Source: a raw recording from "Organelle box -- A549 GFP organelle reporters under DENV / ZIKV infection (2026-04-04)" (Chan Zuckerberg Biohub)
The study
Live human A549 lung adenocarcinoma cells, each well carrying one GFP-tagged organelle marker, were imaged in 3D by spinning-disk confocal under three conditions: uninfected, dengue-infected and Zika-infected. The GOLGA2 line has two wells per condition.

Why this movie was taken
It is one of 18 dengue fields (wells B2 and B5) with this marker, in a collection made to compare organelles across conditions over time; it was not chosen for what it shows. This field is from well B5. Left: GFP-tagged GOLGA2, marking the Golgi apparatus. Right: label-free phase, one plane. Five frames, at 0, 6, 12, 18 and 24 h after the first. Filming began a few hours after virus was added; exact delay and dose are not given. Scale 0.352 µm per pixel. GFP is a maximum projection that may not span the cells' whole depth, reduced in size, with gamma 0.7 and fixed contrast; the brightest parts can saturate. Bleaching, drift and focus are uncorrected. No channel shows which cells are infected, and cells can move, divide or detach unseen between frames. Fields of one well may overlap and are not independent replicates.

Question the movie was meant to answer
Do Golgi appearance and cell appearance change over 24 h in a dengue-infected well, and how does this compare with uninfected and Zika-infected wells?

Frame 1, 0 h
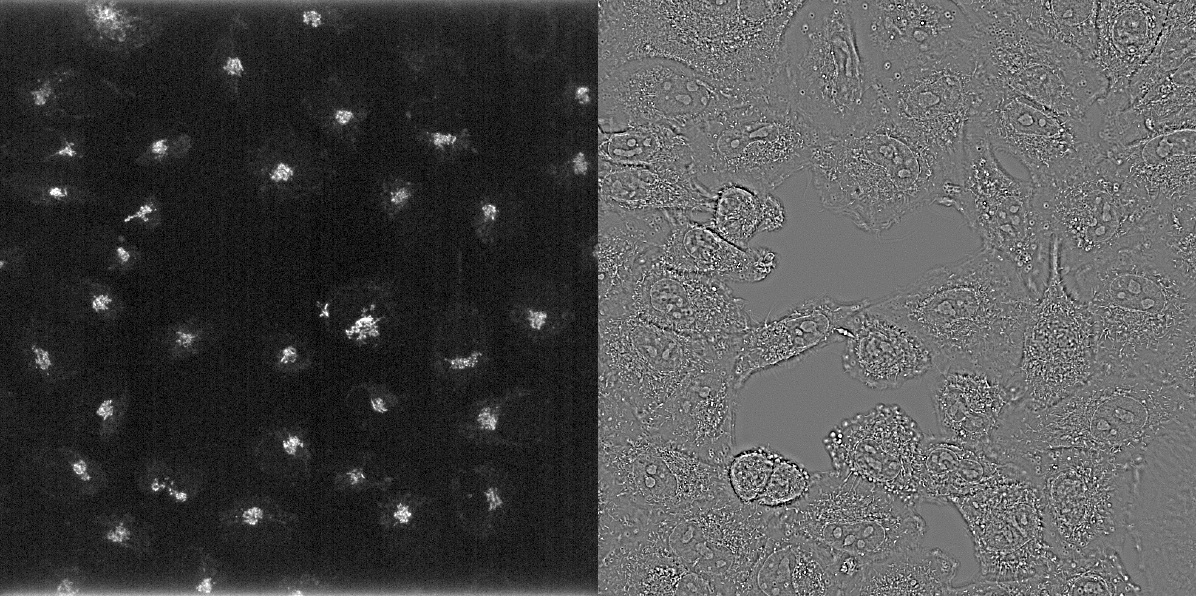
These A549 cells each hold their Golgi as a single ribbon of linked stacks. GOLGA2 (GM130), a matrix protein of the cis face, helps tether carriers arriving from the ER and join stacks together. In other mammalian cells, dynein gathers these stacks along microtubules at the centrosome, so ribbon shape reports on trafficking, the cytoskeleton and the cell cycle. Dengue depends on this pathway: it replicates on remodelled ER membranes, buds into the ER lumen, and its particles mature through the Golgi, where furin cleaves prM. The experiment asks whether that load, or the cell's response to it, alters the Golgi over a day.

At this point most cells still have an intact Golgi: GOLGA2 is concentrated in one compact, knotted cluster per cell, with only faint signal elsewhere. The clearest exception is a tightly apposed rounded pair, whose two small masses with specks between them fit newly divided daughters rebuilding their Golgi. A few other ribbons are stretched, and one is much larger with a separate piece, perhaps in a large or polyploid cell; uninfected cultures vary this way too. Most cells are spread, with clear nuclei and nucleoli, in a monolayer with open gaps. A few cells with knobbly, ruffled or granule-studded margins keep nuclei and compact Golgi, so they are not mitotic; they may be poorly spread or mildly stressed. Nothing here identifies infected cells, and early infection could look just like this.

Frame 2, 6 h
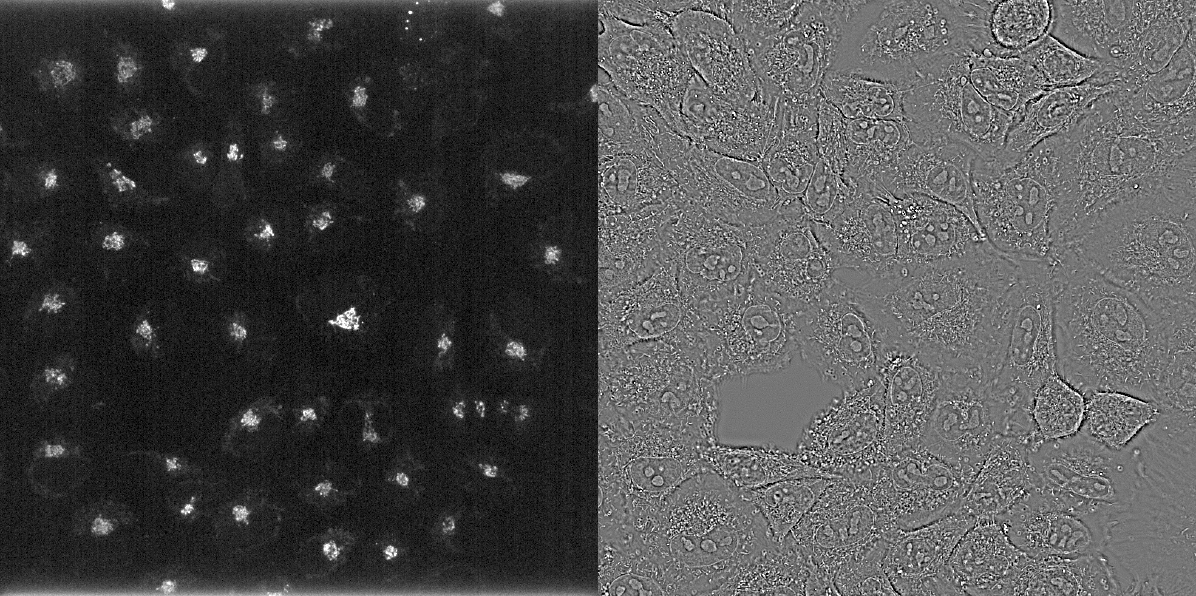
The culture is growing and spreading over the substrate while most cells keep a compact Golgi ribbon, so six hours of exposure has caused no obvious population-wide Golgi collapse. Cells have filled most of the open spaces, leaving one clear central gap, and the field holds more GOLGA2 clusters, through division, migration or both.

The Golgi that is visibly broken up is mostly explained by mitosis. A round, sharply outlined cell at the upper edge contains only small GOLGA2 dots, as expected when mitotic kinases unlink and vesiculate the ribbon. Two adjoining angular cells each hold two small clusters, probably new daughters: in other mammalian cells, twin Golgi masses form after division and later merge.

The unusually large Golgi is now tighter, without its nearby satellite, which may have rejoined it or belonged to another cell. The earlier rounded pair and knobbly cells are no longer evident; most probably flattened, which argues against lasting stress, though detachment could be missed.

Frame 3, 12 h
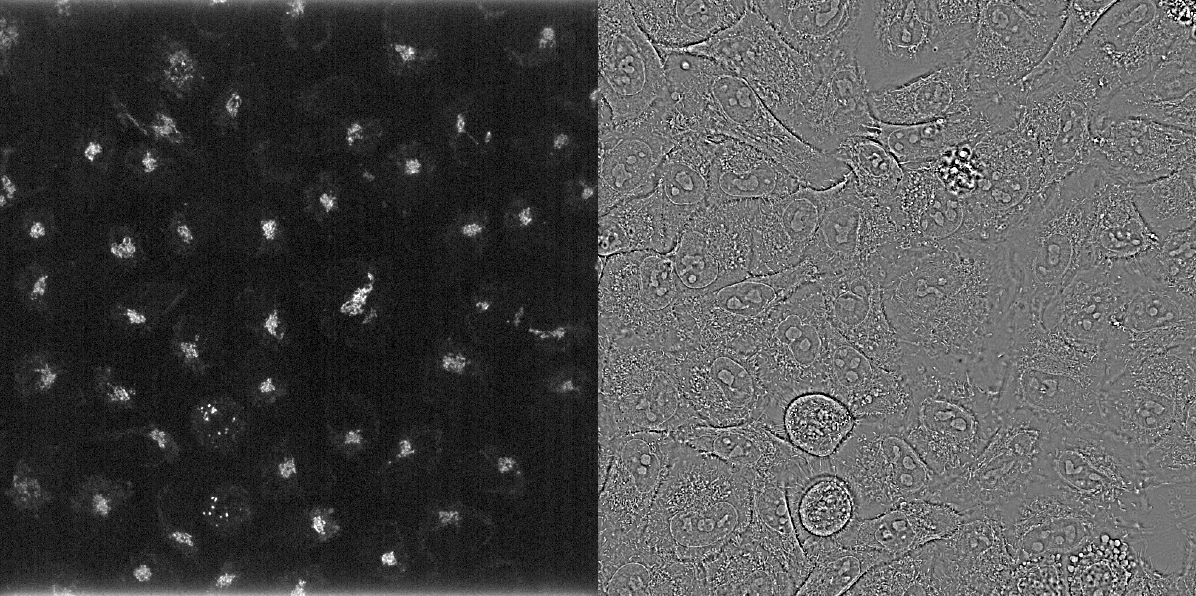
Most A549 cells keep a joined Golgi ribbon while the culture goes on dividing and migrating, so there is still no clear population-wide Golgi response. Neighbouring cells have closed the central gap, though small bare areas remain near the edges.

Division again accounts for the clearest Golgi breakdown. Two rounded cells have replaced their ribbons with a few bright GOLGA2 dots in a faint cytoplasmic haze, as expected when mitosis disperses the stacks. The paired-Golgi daughters cannot be traced across six hours.

A few interphase Golgi are now drawn out: the unusually large one is elongated with pieces beside it, and a neighbouring cell has a thin, broken strand. Migration or crowding could pull the ribbon along microtubules this way; early infection is possible but unproven.

A knobbly cluster with little GOLGA2 of its own is probably a dying cell or its debris, and a second one lies partly in view at the upper corner. Two adjoining cells at the lower edge are packed with refractile vesicles or droplets but keep visible nuclei. Similar granules were present in a cell here at 0 h, and uninfected wells also show granular cells and an occasional knobbly body, so neither points to dengue by itself.

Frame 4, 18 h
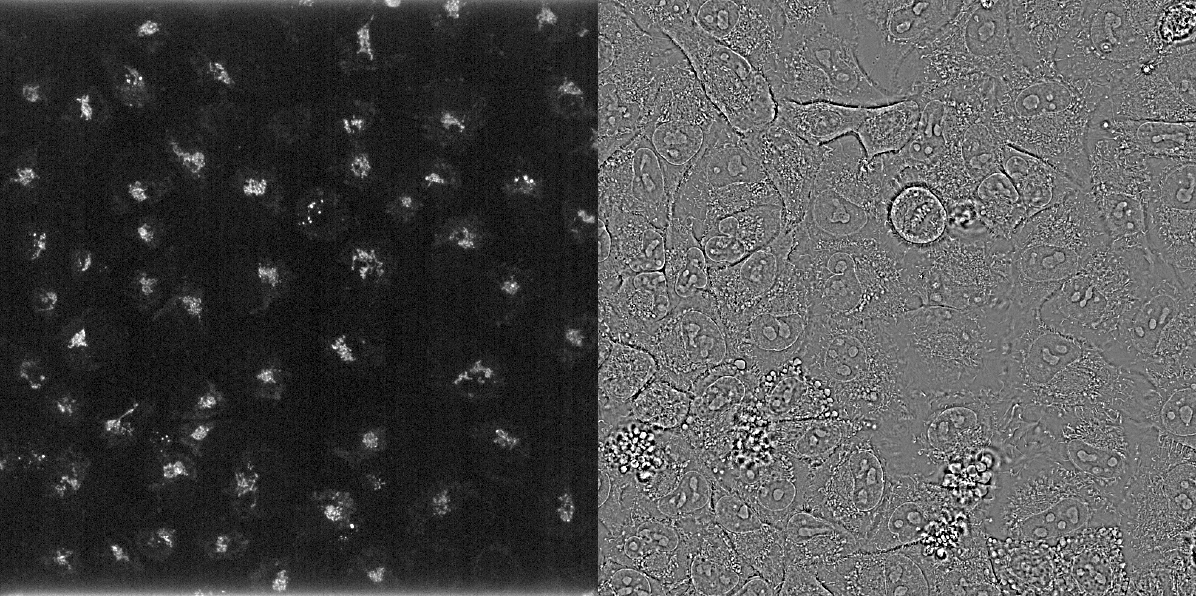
The interphase Golgi of the A549 culture is now loosening across many cells, and probable cell death appears in the same interval. Ribbons stay beside the nucleus but become open, ring-like or beaded: among Golgi away from blebbed bodies, those filling under about two-thirds of their own outline rose from about 20% at 6 and 12 h to about 42%. In two uninfected fields the share at this hour is 2 to 8%, so growth and filming alone do not readily explain it. In other cell lines dengue expands and disperses GM130, and NS1 expression alone can do so [PMC8648732]; here, infected cells cannot be picked out.

Four new knobbly clusters lie among the cells in the lower half, resembling blebbed apoptotic bodies. Where they sit, GOLGA2 shows mostly scattered dots or little signal, apart from ribbons that may belong to neighbours. Caspases cleave several golgins in dying cells [PMC4635215]. A small knobbly body near the 12 h cluster may be its remnant.

Division continues: a rounded cell has its chromosomes in a central band, probably metaphase, and its Golgi reduced to bright dots. The two earlier mitotic cells probably divided. The cell with the unusually large Golgi may have too: two flat cells now abut near its place, and their Golgi each carry about half the 12 h signal.

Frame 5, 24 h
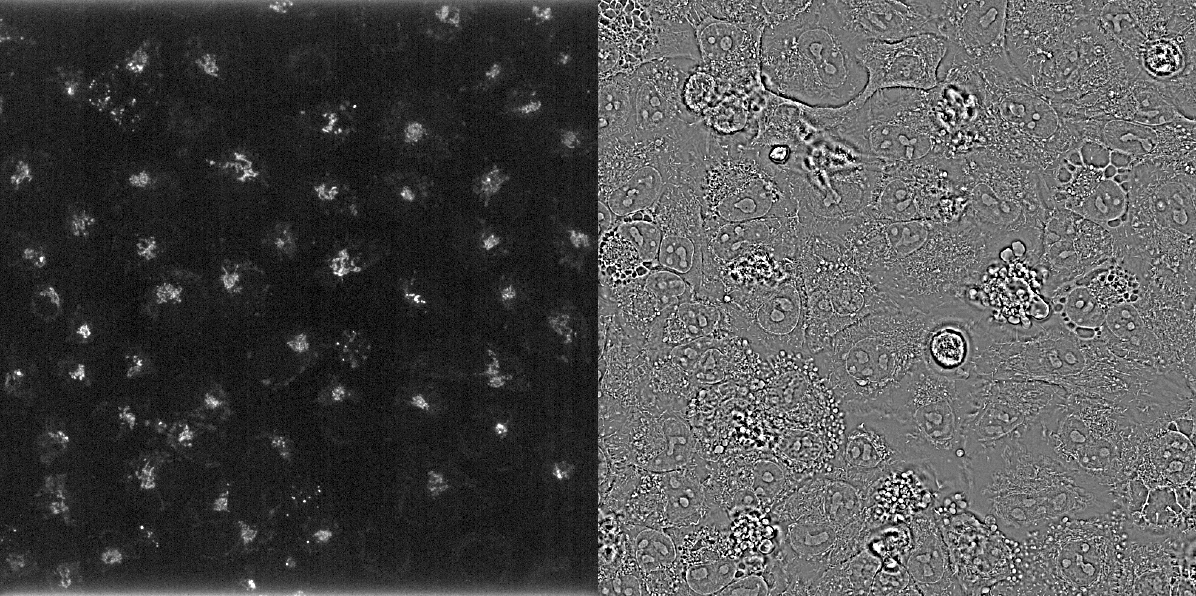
The A549 culture has shifted from mostly growth to widespread stress and probable cell death, and the Golgi loosening persists. Most attached cells still gather GOLGA2 beside the nucleus, but about half of the Golgi away from blebbed bodies are now open or beaded, against 5 to 10% in two uninfected fields. A central ribbon looks tighter than at 18 h, but the population has not recovered.

Knobbly clusters are now more numerous and spread across the field. Three of the most disrupted Golgi lie at such sites: scattered GOLGA2 dots under a blebbed group near the upper left and under a lower cluster, and short bright pieces at a large cluster right of centre. This supports Golgi breakup as part of dying. A small round refractile cell with dispersed dots is only about 13 µm across, against about 20 to 23 µm for the mitotic cells at 12 and 18 h, so it is more likely shrinking or detached than dividing. The metaphase cell is gone, so it probably divided.

Several cells now contain large vacuoles, perhaps from swollen ER or endosomes, though some retain a cohesive Golgi, so vacuolation does not require ribbon loss.

The uninfected fields lack this vacuolation and widespread blebbing, which favours an effect of infection, direct or through bystander stress; no marker shows which cells carry virus.

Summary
A549 cells keep their Golgi as one ribbon beside the nucleus. GOLGA2 helps tether ER-derived carriers and link the stacks, and dengue particles mature through this organelle. At 0 h most cells had a compact ribbon in a monolayer with gaps, and one rounded pair was probably newly divided. By 6 and 12 h the culture had filled most of this space, and rounded cells with GOLGA2 reduced to dots showed mitosis taking the Golgi apart. At 12 h knobbly bodies and granule-packed cells appeared, but uninfected wells show these occasionally too. At 18 h division continued, four new blebbed clusters suggested death, and interphase Golgi loosened: the share of open or beaded clusters away from blebbed bodies rose from about 20% to 42%, then to about half at 24 h. By 24 h blebbed clusters were widespread, several cells held large vacuoles, and GOLGA2 was scattered at some dying sites. Most attached cells still had a recognisable perinuclear Golgi. Signal per Golgi also fell, but it fell in uninfected wells whose Golgi stayed compact, so dimming does not explain the loosening.

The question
In this field both change. Cell appearance goes from a spread, growing monolayer at 0 to 12 h to one with blebbed clusters at 18 h, and more clusters plus large vacuoles at 24 h. Golgi appearance changes from compact ribbons to looser, more open ones from 18 h, in cells away from blebbed bodies; full fragmentation is rarer, following mitosis (6, 12 and 18 h) or probable death (18 and 24 h). Two other dengue fields, one from the other well, behave alike, with just over half of the Golgi loose at 24 h, while two uninfected fields stay at 5 to 10%, one of them nearly as crowded. One Zika field shifts the same way at 18 h (few cells; mixed at 24 h) and also has blebbed and vacuolated cells. So the late changes go with infected wells and do not clearly separate dengue from Zika. With few wells and no infection marker, direct infection and bystander stress cannot be told apart.

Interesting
1. Large vacuoles fill several cells at 24 h, some with a cohesive Golgi. They also occur in the other dengue and Zika fields checked, but not in two uninfected ones. They could be swollen ER, as in the paraptosis-like vacuolation reported for Zika [PMC6971992], or swollen endosomes. The vacuoles are clear, their origin is not. Test with ER and late-endosome markers plus NS3 or dsRNA staining, in all three conditions.

2. Golgi loosen in cells away from blebbing and scatter fully at blebbed sites, both first evident at 18 h. Loosening may be a response to infection, as GM130 dispersal in other dengue-infected lines suggests [PMC8648732], or an early step toward death. Confidence is moderate to high for the loosening, low for the order, since six-hour gaps hide it. Test with 10-minute imaging, an infection reporter, a caspase-3 reporter and a caspase inhibitor.

3. The unusually large Golgi is tight at 6 h and drawn out at 12 h; at 18 h two Golgi, each with about half its signal, lie in abutting flat cells near its place. A large, perhaps polyploid, cell may have divided and shared its Golgi equally. Confidence is low to moderate, since the division was not seen. Test with continuous tracking plus DNA and centrosome labels.

